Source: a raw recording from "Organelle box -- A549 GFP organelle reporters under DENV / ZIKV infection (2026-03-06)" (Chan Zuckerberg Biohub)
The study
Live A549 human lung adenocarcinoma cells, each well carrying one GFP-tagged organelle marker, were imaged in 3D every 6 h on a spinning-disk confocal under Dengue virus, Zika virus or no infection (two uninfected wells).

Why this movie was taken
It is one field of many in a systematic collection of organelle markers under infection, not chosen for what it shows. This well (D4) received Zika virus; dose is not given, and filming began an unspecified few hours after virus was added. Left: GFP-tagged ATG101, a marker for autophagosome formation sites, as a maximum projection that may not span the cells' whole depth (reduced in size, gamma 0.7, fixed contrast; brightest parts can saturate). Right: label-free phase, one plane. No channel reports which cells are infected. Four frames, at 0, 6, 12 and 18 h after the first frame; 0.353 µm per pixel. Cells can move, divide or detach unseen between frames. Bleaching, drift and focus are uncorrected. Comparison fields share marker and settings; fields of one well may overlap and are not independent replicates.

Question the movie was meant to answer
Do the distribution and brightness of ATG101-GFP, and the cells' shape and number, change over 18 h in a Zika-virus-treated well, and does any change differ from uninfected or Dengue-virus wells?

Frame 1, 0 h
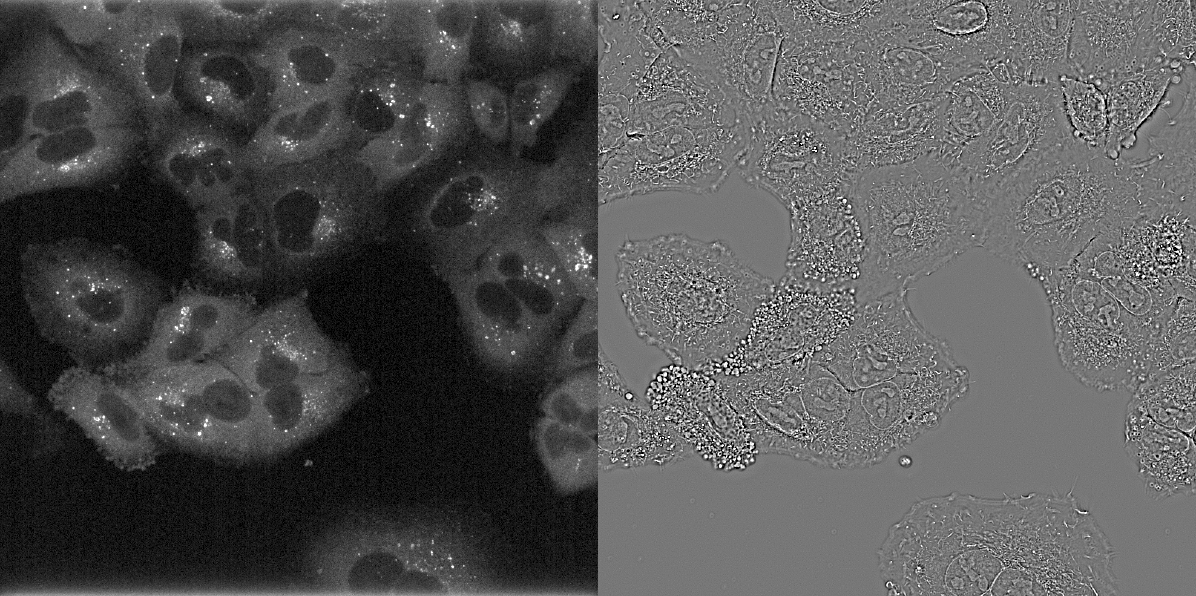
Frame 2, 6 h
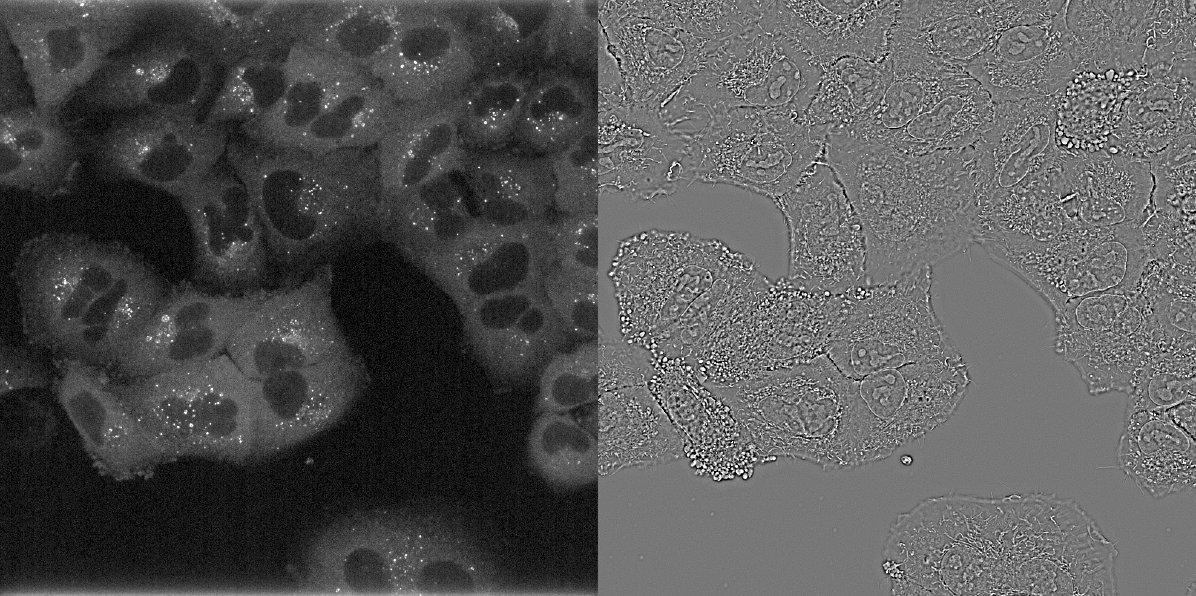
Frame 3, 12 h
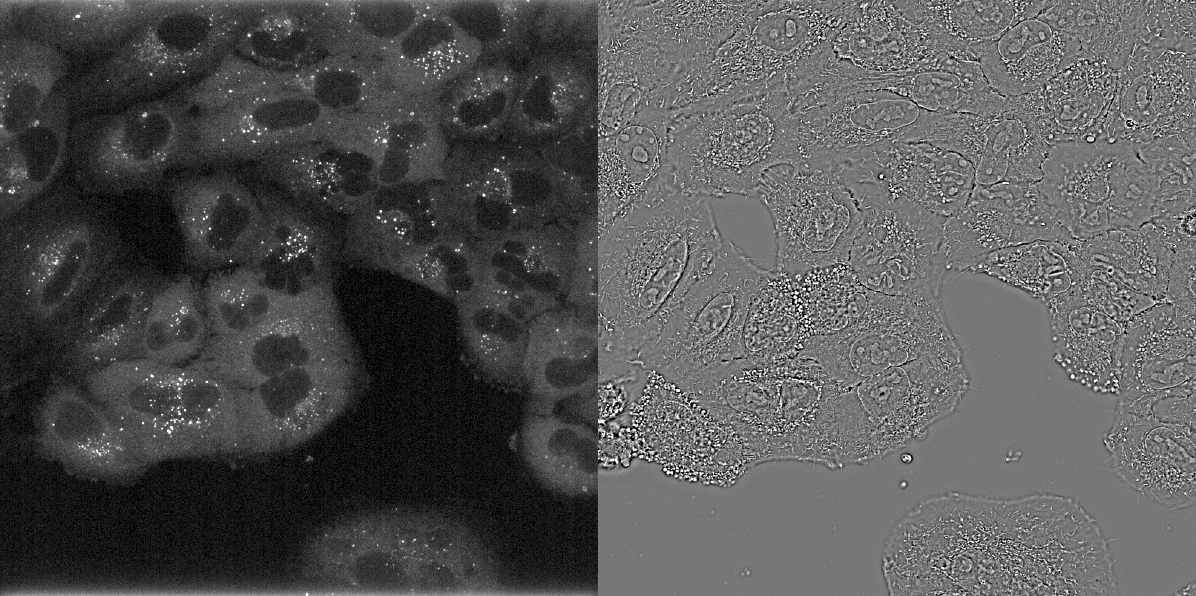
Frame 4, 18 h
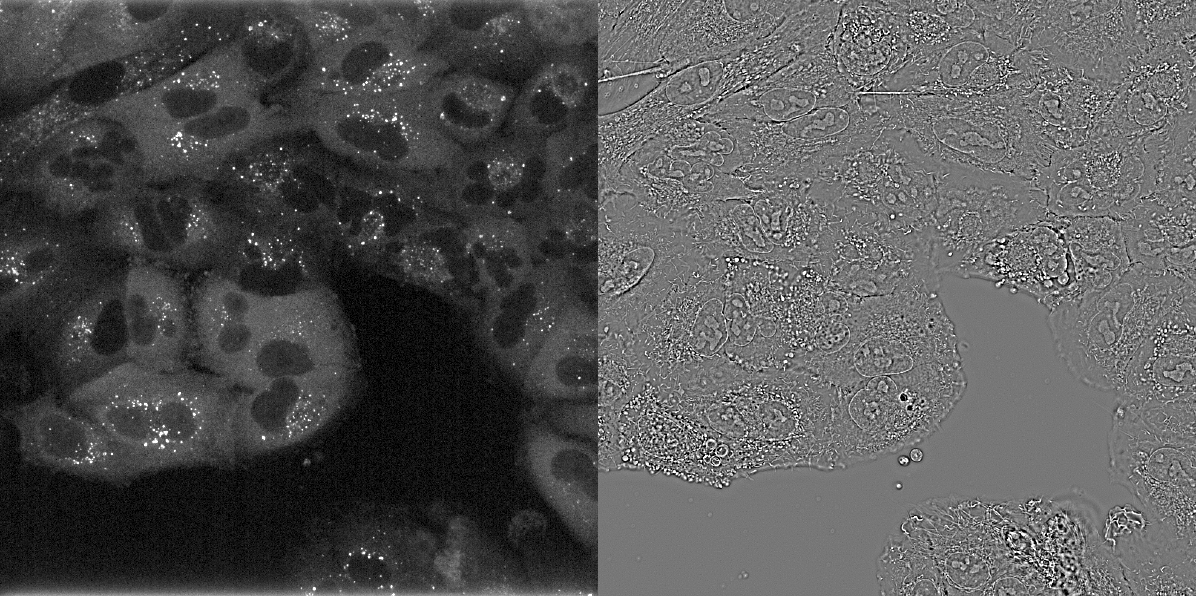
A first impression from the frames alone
ATG101 gathers into compact round or ring-like juxtanuclear compartments that nuclei wrap around. Frames: at 18 h, puncta plus raised diffuse ATG101 fill or rim rounded zones beside crescent or lobed nuclei in at least five cells, one of them a clear rosette. Patches at 12 h precede this, and the upper-right pair had only loose puncta at 6 h. Established: Zika condenses ER into juxtanuclear bodies that bend the nucleus in some cells, and the ULK1 complex starts autophagosomes on ER-associated membrane. Inference: ATG101 may be trapped in or around remodelled ER, as stalled initiation sites or a host response to the replication compartment. A centrosomal endolysosome cluster remains a serious alternative.

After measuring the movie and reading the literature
Zika-treated cells show round bodies dotted with ATG101
By 18 hours of filming, a minority of the ATG101 dot clusters in one Zika-treated well (13 of 79) formed a clear round or ring-shaped body near the nucleus, against 0 of 23 in uninfected and 0 of 33 in Dengue fields; the shape resembles the known Zika replication compartment, but nothing here shows that the bodies are viral.

A flavivirus can gather a cell's ER into one large body beside the nucleus. The question is whether ATG101-GFP shows such a body here. This movie cannot prove it: no channel marks virus or ER, there is one Zika well, and a label-hidden score of phase alone did not separate conditions (strong 5/44 Zika against 2/52 others; with weak checks against 9/52).

What is seen is nonetheless clear. At 18 h several neighbouring cells hold a round body beside or between lobes of the nucleus: a hollow ring, a rosette, filled zones. The upper-right pair had only loose puncta at 6 h, although their nuclei were already indented, so the body need not have caused the dent.

Hiding labels and rotating crops, I scored 207 puncta clusters from six movies. Clear bodies were 13/79 in Zika at 18 h, in all three fields, against 0/23 uninfected and 0/33 Dengue at 18 h and 0/39 in the Zika well at 0 h. Without the main field it is 9/56 against 0/56 (p=0.003), but p=0.052 against uninfected alone. I had seen the fields, and clusters are not replicates. Weak calls included three in Dengue at 18 h and two at 0 h. A looser first round had one clear call each in uninfected and Zika 0 h frames.

The likely identity is known. Zika builds a toroidal or spherical compartment beside a bean-shaped nucleus, 50-300 µm², and one-sided clusters occur in A549. My by-eye size of 77-157 µm² fits. I put this at 0.65.

ATG101's part is weaker. Of 15 chosen Zika sites, 8 had fill at least 1.5 times their surround, partly nucleus, and 3 had none; no control sites were profiled. Over whole fields clusters loosened in Zika and Dengue, and core/cytoplasm at 18 h was higher in uninfected (1.22, 1.48) than in Zika (1.13-1.16). 'Gathers' is therefore not confirmed; dots may be recruited or merely crowded.

A maximum projection could stack dots from several heights into a disc, or over a nucleus. Hollow rings, and a phase body at several of six chosen sites, make this unlikely as the whole account.

The nearest paper opened is PMC8699624. Only the ATG101 appearance is left as new; I found no paper showing it, and the record has none. Staining for dsRNA, ER, FIP200, LAMP1 and gamma-tubulin across several wells would decide.

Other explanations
Ordinary centrosomal, Golgi or endolysosomal cluster, rounder by crowding or nuclear lobing (about 0.2). For: juxtanuclear clusters and indented or lobed nuclei occur in uninfected fields and at 0 h; one clear call in uninfected 0 h in the first round. Against: 0 of 23 uninfected clusters at 18 h.
Well, density or expression difference unrelated to virus (about 0.1). For: one well per virus, and many bodies are in dim cells by eye. Against: 0/39 in the same well at 0 h; not testable further here.
Aggresome-like stress body as a thing separate from replication sites (about 0.05): a check treats Zika clusters in A549 as both, so it overlaps with the best explanation.
For the ATG101 signal alone, crowding, thicker cytoplasm or exclusion rather than recruitment: at least as likely as enrichment.
Projection, display or scorer artefact as the whole account (under 0.05). A maximum projection could stack dots from several heights into an apparent disc or place them over a nucleus; it is less able to make the hollow rings. One-plane phase agrees only at chosen examples.

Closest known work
Nearest: PMC8699624 (opened, passages): Zika condenses ER into a toroidal or spherical viroplasm beside a bean-shaped nucleus in SNB19 astrocytoma cells, with centrosome and Golgi MTOC; Dengue similar but slower. Same shape, position and rise over a day. Differs: ER and viral markers, another cell line; the passages read mention no ATG101. Left as new: only the ATG101-GFP appearance at such a body, in live A549.
PMC10754076 (opened, passages): live superresolution of perinuclear ER replication compartments, 50-300 µm². Same size and place; different marker.
PMC13288479 (opened, passages): one-sided Zika and West Nile clusters at the MTOC, aggresome-like, in A549. Same cell line; different markers.
PMC13517270 (opened, passages): Zika NS3 alone builds a similar spherical compartment; no ATG101 in passages read.
Abstracts only: PMC5977252 (Zika raises LC3 dots in HUVEC), PMC8540618 (Dengue proteins with LC3 autophagosomes); PMC8634480 (FIP200-ATG13 in picornavirus replication).

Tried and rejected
First label-hidden round: threshold too low, many empty crops, so repeated with a stricter detector; its adverse calls are reported above. Automated core/cytoplasm and cluster radius: against gathering. It is centred on puncta peaks, mixes dispersed clusters with bodies and was not validated on visible bodies, so it is weak evidence, but it gives no support. Label-hidden phase-only score: did not separate conditions and missed all five GFP-called bodies among its crops, so by its own positive-control failure it neither supports nor refutes. Not run: matched radial profiles in controls, nuclear-shape counts, tracking of each body from 0 h, fields ZIKV_7, uninfected1_5, uninfected2_8 and DENV_4 (five-movie limit).

